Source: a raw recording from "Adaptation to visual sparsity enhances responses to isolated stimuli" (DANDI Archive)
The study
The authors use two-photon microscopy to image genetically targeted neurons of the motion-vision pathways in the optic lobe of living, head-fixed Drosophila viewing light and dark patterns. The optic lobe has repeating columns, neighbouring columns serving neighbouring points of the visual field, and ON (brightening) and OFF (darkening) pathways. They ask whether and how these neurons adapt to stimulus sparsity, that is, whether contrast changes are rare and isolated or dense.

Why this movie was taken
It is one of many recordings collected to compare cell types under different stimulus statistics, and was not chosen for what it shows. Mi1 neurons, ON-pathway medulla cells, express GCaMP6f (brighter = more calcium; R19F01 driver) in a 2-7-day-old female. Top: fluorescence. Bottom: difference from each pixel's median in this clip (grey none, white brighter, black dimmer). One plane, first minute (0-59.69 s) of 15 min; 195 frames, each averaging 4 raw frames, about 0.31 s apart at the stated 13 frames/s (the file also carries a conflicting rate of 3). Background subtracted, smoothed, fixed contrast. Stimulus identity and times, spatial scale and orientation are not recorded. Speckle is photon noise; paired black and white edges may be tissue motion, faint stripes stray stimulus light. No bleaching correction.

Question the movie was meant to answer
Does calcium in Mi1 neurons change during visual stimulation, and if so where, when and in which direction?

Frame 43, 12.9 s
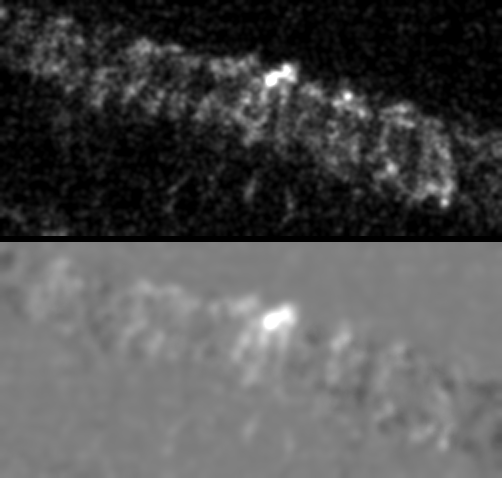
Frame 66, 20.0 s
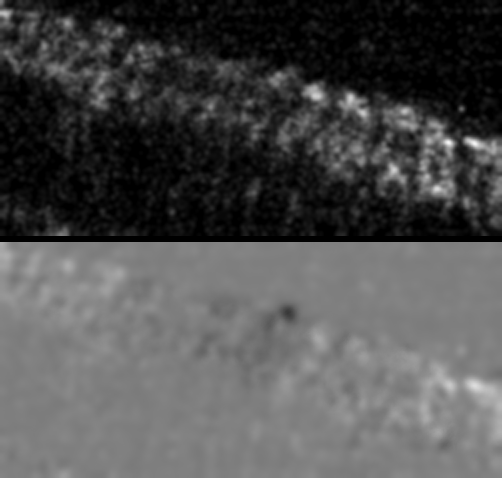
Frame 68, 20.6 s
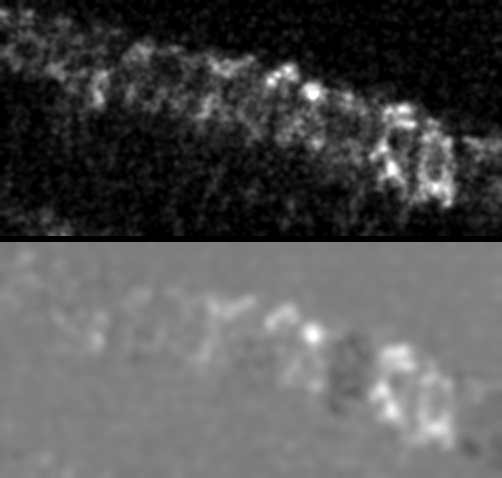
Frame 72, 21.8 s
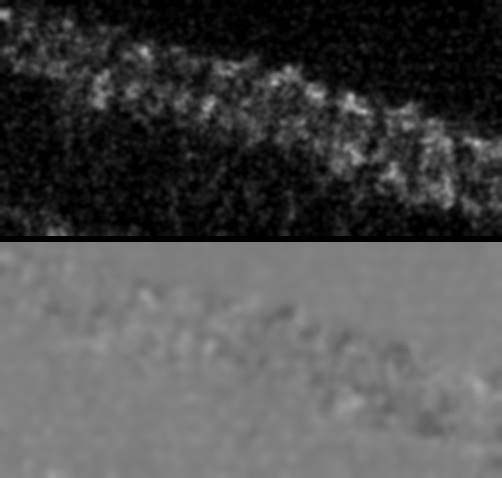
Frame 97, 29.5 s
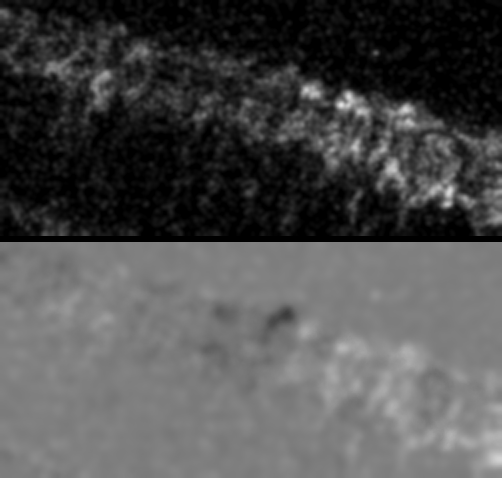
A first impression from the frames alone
The roughly 6 s bursts form two interleaved series about 12.3 s apart that tend to run in opposite directions along the row. The burst times in the notes are unevenly spaced. One series falls at 7.7, 20.3, 32.0, 44.3 and 56.6 s, the other at 13.2, 25.5, 37.5 and 49.8 s. Within each series the spacing is about 12 s, while successive bursts alternate between shorter (about 5-5.5 s) and longer (about 6.5-7 s) gaps. In the second series, excitation passes from the opposite end inward at 25.5, 37.5 and 49.8 s. In the first it passes outward at 20.3, 32.0 and 56.6 s. The burst at 44.3 s is an exception because it runs inward. A bright feature sweeping to and fro across the columns' receptive fields would explain alternating gaps, reversed order and the timing shared with other flies. The stimulus itself is inferred. The early burst at 4.3 s does not fit either series.

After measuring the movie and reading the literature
Alternating sweeps across Mi1 columns every six seconds
Three of the five fly recordings of Mi1 cells that were checked share calcium bursts about six seconds apart; in two of them the bursts cross the row of columns in alternating directions, as if something swept to and fro, but in the movie where this was first claimed the alternation of direction could not be found.

The decisive tests proposed by the first reader, raw 13 Hz traces over 15 minutes and the stimulus log, cannot be run here. The test that can be run on the main movie went against its direction claim.

Mi1 cells form one ON-pathway element per column, so a feature moving across the visual field should light columns in order, and in reverse order on its return.

In the main movie nine bursts occur with alternating gaps of about 5.5 and 6.7 s; all four short gaps are shorter than all four long ones. The repeat is about 12.2 s. Two bursts are weak, and the timing would be doubtful alone. But two of five other recordings, both Mi1 from minute zero, burst at the same times within 0.8 s. That points to the display.

Direction in the main movie is not supported. Slopes have the claimed sign in 5 of 9 bursts, p = 0.59-0.69, and off-burst times do as well. At 25.8 s the measurable columns run opposite to the description. The null is weak: planted bursts were recovered in 6 of 6 runs at full or half amplitude but 1 of 3 at quarter amplitude.

In the two sister movies the order does reverse: peak-time slopes have the predicted sign in 9 of 9 and 7 of 7 measurable bursts. Without interpolation, the two ends differ in the predicted direction in 8 of 9 bursts, with one tie, in each. Which gap is longer changes along the band, as a path crossed both ways predicts. Results are less clean in rec_16123823: two B bursts are nearly flat in the planar fit, the far half is mixed, and 2 of 16 shifted combs match the observed difference.

Could processing have produced this? Averaging four frames blurs lags to 0.31 s steps but cannot reverse their sign; the effect survives a change of baseline and dropping interpolation. Scan lag has one sign. Dark tissue tracks the band but at 3% or less of its amplitude. A one-minute excerpt limits the count to four or five bursts per series, and cannot show whether the alternation lasts.

Seen: shared times in three flies and reversed order in two. Untested: that a bar or edge moved, its polarity and speed, and why the main movie shows no order. The nearest paper opened, PMC13211874, maps single Mi1 receptive fields with noise bars but, in the passages read, not column order during opposed sweeps. The record has no stimulus list and the paper was not found. Ordered responses to opposed sweeps are what Mi1 should show (established knowledge), so interest is low; the use is in recovering stimulus timing.

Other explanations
1. Alternating stationary patterns, no motion. For: the main movie alone looks like this. Against: opposite lags in 16 of 16 measurable bursts of two flies, position-dependent gaps. About 8%. A set of discrete flashes placed in order along a path would be hard to tell from motion at 0.31 s.
2. Intrinsic waves or state. For: strong unrelated activity between bursts. Against: times shared by 3 flies. Under 2%.
3. Stray light, tissue motion, scan lag. For: dark area tracks the band (r up to 0.90). Against: at most 3.1% of the amplitude, burst shifts about equal to or below others; scan lag keeps one sign. About 2%.
4. The reader's direction pattern in the main movie is chance. For: 5 of 9 signs right, p = 0.59-0.69, shifted combs do as well; reader's own exception at 44.3 s. About 70% for the direction claim as worded.
5. The two series themselves are partly selected by eye in the main movie. For: weak bursts at 7.7 and 25.8 s. Against: the same clock is strong in two other flies. About 3%.

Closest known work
Nearest opened: PMC13211874 (passages). Same: two-photon GCaMP6f in Mi1 with visual stimulation; Mi1 spatiotemporal receptive fields mapped one cell at a time with ternary noise bars; moving ON/OFF bars and edges in eight directions used for T4/T5 and for C2/C3. Differs: no order of Mi1 columns during opposed sweeps, no 12 s alternation in the passages read. What is left as new: only the recovered timing and alternating order of an unlogged stimulus in two of these recordings.
PMC8371135 (one passage): Mi1 as a central T4 input; same cell and pathway, no sweep timing there.
PMC8658541 (one passage): vertebrate receptive fields, latency offsets following spatial offsets; other animals and cells.
PMC6693563 (not opened, search result only): human moving-bar retinotopic mapping; general principle only.
That local receptive fields are crossed in order by a moving feature is established knowledge.

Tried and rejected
Main-movie direction: per-bin regression, planar fit (17), three sub-ranges (23), half bands, global-median baseline and un-interpolated frames (34): all negative. Shifted-comb null: supports rec_16123761 (0 of 16 reach observed), is weak for rec_16123823 (2 of 16) and negative for main. Column spacing by autocorrelation: no clean period (22). Comb score in three other movies: negative (24). First artefact script failed (18), rerun as 22. Not possible: raw 13 Hz traces, all 15 min, stimulus log.

